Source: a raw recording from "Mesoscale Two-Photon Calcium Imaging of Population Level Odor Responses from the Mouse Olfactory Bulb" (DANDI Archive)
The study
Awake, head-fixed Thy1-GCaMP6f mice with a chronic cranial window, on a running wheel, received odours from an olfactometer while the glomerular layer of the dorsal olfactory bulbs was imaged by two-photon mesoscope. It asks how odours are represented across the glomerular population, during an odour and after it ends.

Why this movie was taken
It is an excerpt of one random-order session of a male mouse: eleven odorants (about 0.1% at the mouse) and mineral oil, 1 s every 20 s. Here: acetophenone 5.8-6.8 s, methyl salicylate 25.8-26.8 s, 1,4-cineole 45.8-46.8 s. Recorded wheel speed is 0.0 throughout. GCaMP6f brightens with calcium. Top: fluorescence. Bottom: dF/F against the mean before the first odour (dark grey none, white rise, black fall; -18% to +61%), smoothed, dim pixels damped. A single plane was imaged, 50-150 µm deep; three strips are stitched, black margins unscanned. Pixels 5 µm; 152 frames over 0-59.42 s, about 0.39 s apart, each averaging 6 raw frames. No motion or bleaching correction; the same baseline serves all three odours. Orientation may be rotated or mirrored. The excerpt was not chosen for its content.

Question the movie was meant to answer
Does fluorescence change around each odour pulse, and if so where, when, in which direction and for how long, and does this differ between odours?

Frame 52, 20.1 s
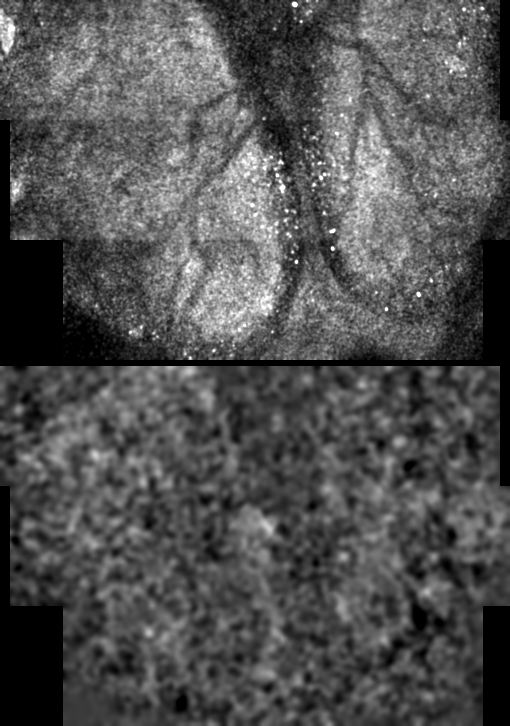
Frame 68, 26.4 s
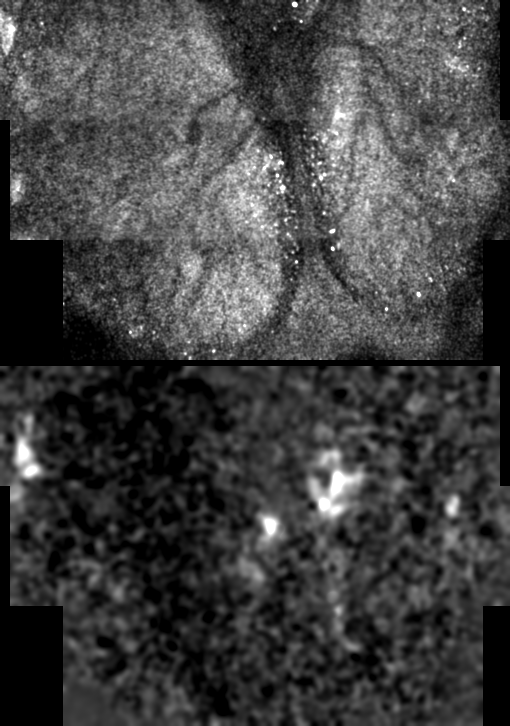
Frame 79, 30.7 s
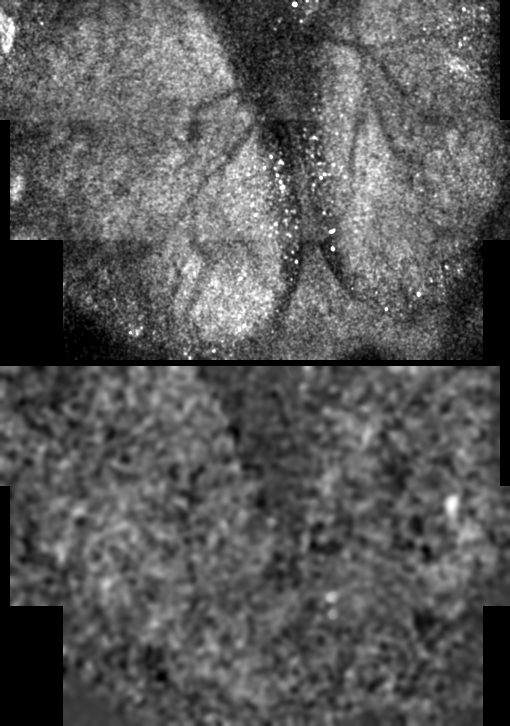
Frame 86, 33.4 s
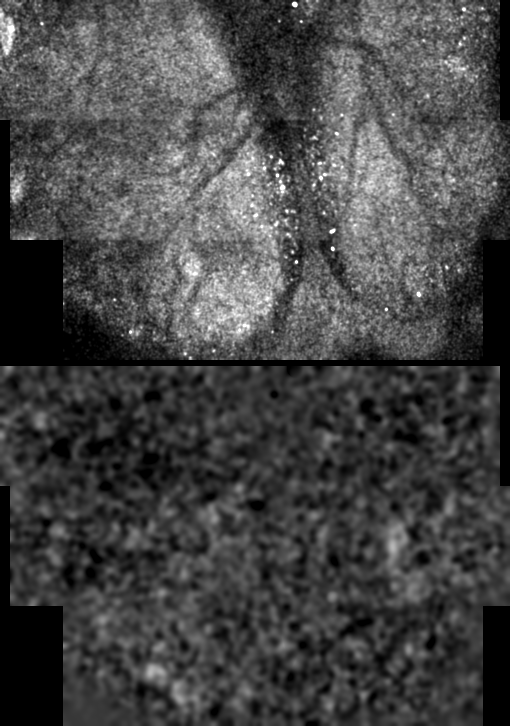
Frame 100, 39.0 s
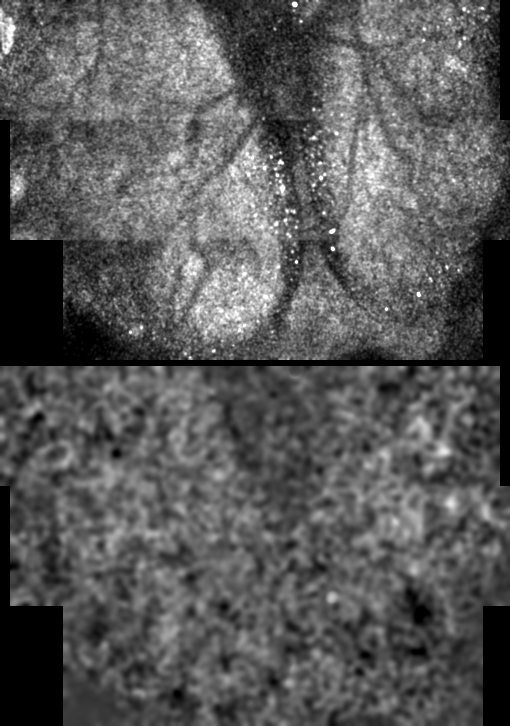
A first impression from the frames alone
One methyl salicylate site peaks after its neighbours and stays active about 5 s after offset. Seen: the site is small at 26.4 s, peaks at 26.8-27.5 s while the medial cluster is already fading to a faint ring, remains bright at 28.7 and 30.7 s, and is nearly gone by 32.3 s. It flickers again near 36.6-39.0 s. Such persistence is longer than GCaMP6f decay is expected to give. Inference: a sensitive receptor population sensing residual odour, or sustained tuft depolarization, may hold the response.

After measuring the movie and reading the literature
One smell spot switches off very slowly
After one one-second puff of methyl salicylate, one spot in a mouse's smell centre lit up about 0.4 s after six neighbours and faded over 10-15 s while they faded within about a second; one trial in a second mouse showed one similar spot, but whether it recurs in the same animal is untested.

The test that would decide the matter, methyl salicylate repeated in the same mouse, could not be run on these excerpts. The nearest substitute went against a fixed property: in mouse 126, trans-cinnamaldehyde gave slow decay (tau over 2 s) at 8 of 17 sites and on the next presentation at 0 of 7.

A glomerulus gathers the input of one odorant-receptor type (established knowledge); Thy1-GCaMP6f shows calcium in the mitral and tufted dendrites inside it. In this trial methyl salicylate lit several sites, and one behaved differently. It is an oval of about 54 by 94 µm on the lateral side of the right-hand bulb in the image. It reached half its rise at 0.60 s after valve opening, against 0.10-0.33 s at six others, stayed high while they fell, and decayed with a time constant of 4.4-4.7 s (2.5 s if an offset is allowed) against 0.3-1.0 s. A tail lasted until about 42 s, longer than first reported. The flickers are not separable from noise.

The six neighbours are an internal control: same indicator, pulse and frames, yet quick to shut off. Averaging six raw frames limits the delay to about one frame but cannot create the tail. Lateral shift was about 0.1 pixel; axial movement was not measured.

One other available movie has methyl salicylate, in mouse 125. Its strongest late site is nearly the same size, 565 µm lateral to the medial methyl salicylate band (630 µm in the main movie), rises at 0.93 s against 0.29-0.63 s at seven others, and decays over 7.2 s against 0.5-0.9 s. It is weaker, does not fully return to baseline, and that mouse was running. Positions differ by 120 µm on the other axis, and neither mouse shows a clear left-bulb partner.

Slow sites are not special to this odour: 26 of 175 sites in one-second pulses fit tau over 2 s, 2 of 47 for methyl salicylate, though some fits are poor. A stricter count found them after 7 of 14 odour pulses, 0 of 1 mineral oil and 0 of 10 sham windows.

Cause is untested. The reader's sensitive-receptor idea sits awkwardly with the late onset; slow mucosal or receptor kinetics, or tuft circuitry, fit as well.

The source paper decodes odour for 10-15 s after such pulses and stresses inverted OFF patterns; no passage I read describes a glomerulus that keeps responding. The nearest paper opened, PMC8059884, already reports prolonged, glomerulus-specific glutamate signals after offset. What remains new is one slow methyl salicylate site at a similar mediolateral place in two of two mice, one trial each.

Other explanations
1. Slow receptor, mucosal or zonal kinetics (slow arrival and washout, or a nasal metabolite). For: late onset with slow decay, in 2 of 2 mice. Against: no direct test; the metabolite idea is speculation prompted by acetophenone-to-methyl-salicylate conversion (PMC5579037). About 35%.
2. Sustained tuft depolarisation or persistent mitral/tufted firing. For: Thy1-GCaMP6f reports postsynaptic dendrites; slow decay varied between presentations of another odour, as a state-dependent circuit would allow. Against: does not by itself predict late onset. About 28%.
3. High-affinity receptor sensing residual odour. For: declining tail. Against: late onset; no odour trace at the nose for this trial. About 20%.
4. Spontaneous event or release from inhibition coinciding with the pulse. For: single trial. Against: silent in the rest of the minute, pulse-locked, similar site in a second mouse. About 12%.
5. Artefact (motion, saturation, indicator overload, bleaching). Against: shift about 0.1 px; site peak 1.3, while sites at 1.8-2.5 in mouse 125 decay with tau 0.8 s. Axial movement was not measured, but would have to hit one oval only. Under 5%.

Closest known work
Nearest: PMC8059884 (opened), glutamate imaging on mitral/tufted dendrites in mice. Same: 'prolonged increases that returned slowly to baseline after odorant offset', specific to glomerulus and odour and repeatable. Differs: glutamate, mostly anaesthetised for this result, 2-s pulses; no methyl salicylate site compared across mice in the passages read. Left as new: only the late onset with slow decay for methyl salicylate, at a similar mediolateral place in two mice, one trial each.
PMC13066794 (opened): same dataset; population decoding persists 10-15 s; no single-glomerulus account seen.
PMC6768483 (opened): regional differences in sensory rise times, not decay of one glomerulus.
PMC5579037 (opened): CYP1a2 converts acetophenone to methyl salicylate, and MOR161-2 responds; no kinetics seen.
PMC5890244 (opened): M72 sister-cell diversity, first sniff only.
PMC9352350 (opened): sensory input map; no passage found on methyl salicylate kinetics.
Matsumoto 2009 (persistent mitral discharge) and Patterson 2013 (odour afterimage): seen only as citations, not opened.

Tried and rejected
Lateral motion, display clipping, repeated frames, bleaching and large-response indicator overload were tested or argued out. Averaging and stitching: six raw frames per frame blur timing to 0.39 s, so the onset delay is about one frame, but they cannot make a tail of seconds; three of the six comparison sites lie in the same strip, so strip order does not explain the delay. The excerpt gives only one methyl salicylate trial. Flickers at 36-39 s: not separable from noise. Uniqueness to methyl salicylate: rejected; slow sites also follow acetophenone (168, 56; tau 3.5 s) and, in mouse 125, eugenol (141, 436; tau 6.9 s), among others. Late activity after cineole in the main movie coincides with bulb-wide episodes near 44 and 49 s and was not counted. In mouse 125 other late spots (z 11.8 and 11.7) had almost no early response and may reflect drift or running. The 5 s allyl sulfide movie (tau >2 s at 36 of 40 sites) was left out of the short-pulse counts.

